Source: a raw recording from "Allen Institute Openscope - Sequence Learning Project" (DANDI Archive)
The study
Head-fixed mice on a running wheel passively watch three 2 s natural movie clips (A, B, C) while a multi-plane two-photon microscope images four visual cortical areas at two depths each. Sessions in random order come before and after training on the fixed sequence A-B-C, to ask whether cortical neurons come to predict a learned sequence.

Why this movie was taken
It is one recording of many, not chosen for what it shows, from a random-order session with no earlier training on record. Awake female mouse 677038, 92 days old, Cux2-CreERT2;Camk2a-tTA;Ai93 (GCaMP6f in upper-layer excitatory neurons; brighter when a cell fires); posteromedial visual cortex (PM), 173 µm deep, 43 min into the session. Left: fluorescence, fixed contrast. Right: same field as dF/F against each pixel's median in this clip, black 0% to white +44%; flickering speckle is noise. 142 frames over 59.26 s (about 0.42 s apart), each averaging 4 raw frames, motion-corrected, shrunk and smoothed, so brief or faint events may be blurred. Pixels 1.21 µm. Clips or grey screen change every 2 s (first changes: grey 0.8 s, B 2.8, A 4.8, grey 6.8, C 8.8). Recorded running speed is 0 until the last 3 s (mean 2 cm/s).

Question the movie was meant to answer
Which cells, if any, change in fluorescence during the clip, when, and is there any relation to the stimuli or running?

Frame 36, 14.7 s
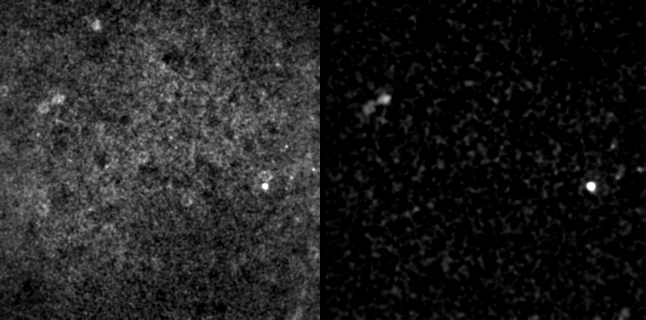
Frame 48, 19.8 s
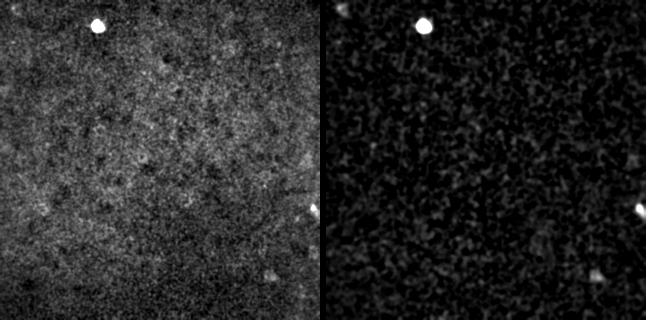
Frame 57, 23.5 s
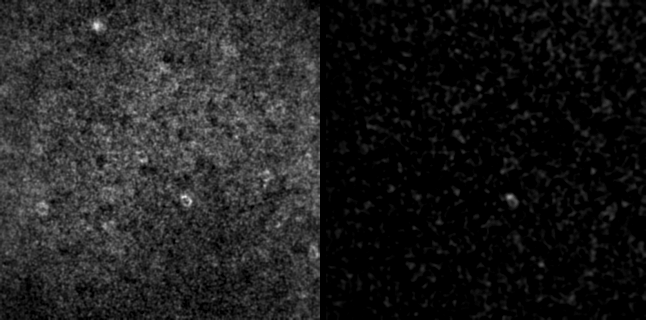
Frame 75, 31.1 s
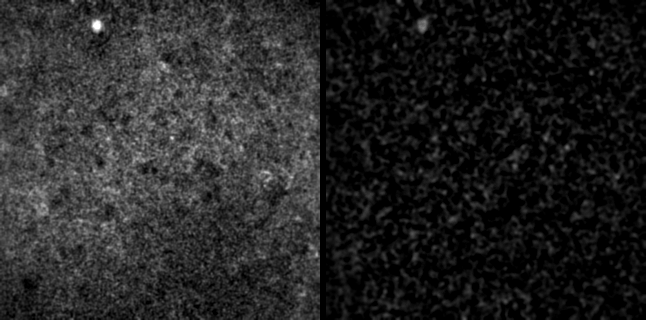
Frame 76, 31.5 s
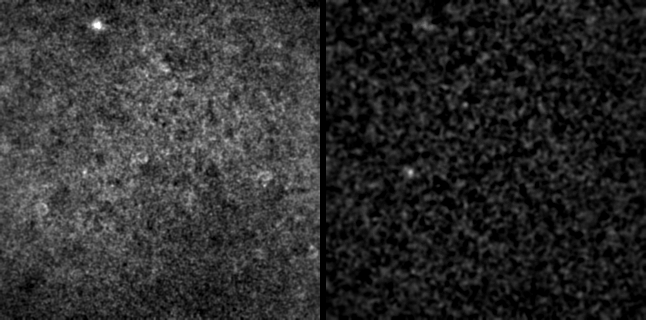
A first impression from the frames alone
One compact cell is active soon after the onset of clip C on four occasions, an apparent stimulus preference the summary missed. The notes, read together, place the same site active at 9.2 s (weak), 13.0-13.4 s, 45.0-45.4 s and 57.2 s; the sheets confirm the same position at 13.4, 45.4 and 57.2 s. Clip C began at 8.8, 12.8, 44.8 and 56.8 s, so every clear event falls about 0.2-0.6 s into C. At least one other C (38.8 s) gave no reported response, so it is not fully reliable. The last three events are not explained by one slow transient, and the mouse was still for the first three. Early-C selectivity in a sparse upper-layer cell is a plausible inference; it weakens the summary's statement that no cell follows the stimuli consistently. The match was found after looking, among many cells.

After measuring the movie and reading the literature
One spot in visual cortex favours clip C
In a resting mouse, one small spot in a higher visual area lit up within about half a second of movie clip C on 6 of 10 showings (four clearly), and the matching spot in a recording of the same field 24 days later was weakly active on 6 of 8 showings of C and on none of 21 other trials.

The first reader saw a compact spot in posteromedial cortex light up soon after clip C began. The spot is real: events at 9.2, 13.0, 45.0 and 57.2 s share one position to about a pixel, with negligible frame motion, and reach 3.8, 5.2, 6.2 and 9.3 robust SD.

The account needs correcting. C was shown ten times: four clear responses, two weak, four none. Clip B has two events in eight trials; A and grey have none in eleven scored trials. At a 2.5 SD threshold all seven event onsets fall within about half a second of a stimulus change; the timing effect holds at thresholds of 2.0-3.5 SD (p=0.0002-0.005).

This minute alone does not prove a preference. The site's own label test gives p=0.003, correction over the field gives 0.10 or worse, and C against B alone is marginal (0.044). A whole-session test could not be run.

One held-out movie could decide: same mouse and field, 24 days later, after three A-B-C training sessions. Registered by anatomy, the mapped point exceeds 1 SD in 6 of 8 C trials and 0 of 21 others. The responses are weak: at 2 SD only one C trial remains. Still, no label permutation of 20,000 matched the difference, C beats B alone (p=0.005), and the effect is positive at every mapped position within 4 px. The strongest C peak in that field lies about a pixel away. The joint test over positions and labels gives corrected p=0.003. Four unrelated movies show nothing at those pixels.

The best explanation is one upper-layer excitatory neuron tuned to something in the opening of C and firing on only some trials. What is seen is a clip-dependent signal at one place in two sessions. That it is a soma, and the same cell, is inferred; the visual feature and the cause of failures are untested. Label-blind processing cannot produce clip preference, but frame averaging limits timing to about 0.4 s and saturation hides the size at 57 s. Stray light from the bright upper-left neuron is unlikely, and running cannot explain events before 57 s.

The result is largely expected. V1 neurons fire in sparse, timed, unreliable episodes to movies, with rate changing over weeks (PMC8397750), and nearly all AM-PM units are movie-tuned (PMC10619982). What is left is one PM site keeping its preferred clip across sequence training, a question PMC8397766 leaves open for higher areas. It is an exception here: label maps barely correlate between sessions, and a more selective A site did not repeat.

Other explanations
1. Chance coincidence among many sites: about 4%. For: field-wide p of 0.10 or more in the first minute. Against: same place and clip in a held-out session.

2. A response to any change of stimulus, stronger for C: about 6%. For: both B events are early; small B bump later. Against: A and grey 0/11 in the first clip, all non-C 0/21 later. A shared C-and-B drive is not excluded in the first clip.

3. Small process (dendrite cross-section, bouton) rather than a soma: about 40% as a description of the structure; it leaves the clip preference intact. For: 7-8 µm spot. Against: 12-15 µm extent at 57 s, though saturated.

4. Stray light or a process of the bright first neuron: under 2%. Two of its four large rises (26.9, 56.7 s) are followed one frame later by a site event, two (16.8, 18.9 s) are not; C events at 9, 13, 45 and 47 s have no such rise.

5. Motion, focus or whole-field brightness: about 3%. Shifts at most 0.2 px; local background subtracted; later whole-field brightness is no higher in C (1.12) than B (1.16). Axial motion was not measured.

6. Two different neighbouring cells in the two sessions, both preferring C: about 20%. A second, weaker joint C site lies near (172,124).

7. Running: recorded speed is 0 for every event before 57 s. Pupil and arousal not available.

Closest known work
Nearest: PMC8397750 (opened), mouse V1. Neurons fire in sparse, well-timed but stochastic episodes to repeated natural movies; timing is stable and rate changes over weeks. Same: brief event at a fixed movie time, trial failures, recurrence after weeks at altered strength. Differs: V1, whole populations, no sequence training. Left as new: one site, in PM, across sequence training.

PMC8397766 (opened): V1 movie responses drift over weeks; it leaves higher areas open. Differs: area and scale.

PMC10619982 (opened): 97% of AM-PM units are movie-tuned (Neuropixels), also in immobile mice. Differs: spikes, not followed over weeks in the passages I read.

PMC8856714 (opened): same mouse line, PM included, naturalistic movies; population measures, not single-cell preference across sessions.

PMC10849505 (opened): V1 layer 2/3 grating sequences; element-selective cells; cells not tracked across days.

PMC7018721 (not opened, abstract only): sparse, variable V1 responses to natural images.

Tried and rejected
- First clip alone as proof: field-wide p=0.10, 0.28, 1.0.
- Suppression when C follows C: first clip -1.1, -0.5, 1.7; later 1.7, 0.9. Too few and inconsistent.
- Sequence prediction: not testable in the first session, which has no earlier training on record.
- Event detection at 3.5 SD in the later movie does not list this site among those with 3 or more early events; only trial averages show it.
- A different site, (39,195), breaks the claim that no cell follows the stimuli more firmly: A 5/6, B 1/8, C or grey 0/15, corrected p=0.002. It does not repeat later.
- Field-wide label maps barely correlate between sessions (C 0.09, A 0.03), so this repeat is an exception, not a field-wide rule.
- My first check of the bright neuron found no rises because of its threshold; redone in a check.
- Processing as a cause: baseline and local subtraction ignore labels, and 0 of 4 unrelated movies show the effect at those pixels. Averaging four raw frames limits timing to about 0.4 s; display saturation hides the true size and height at 57 s; smoothing blurs spot size. The minute was not chosen for this site, but the site was chosen after looking.

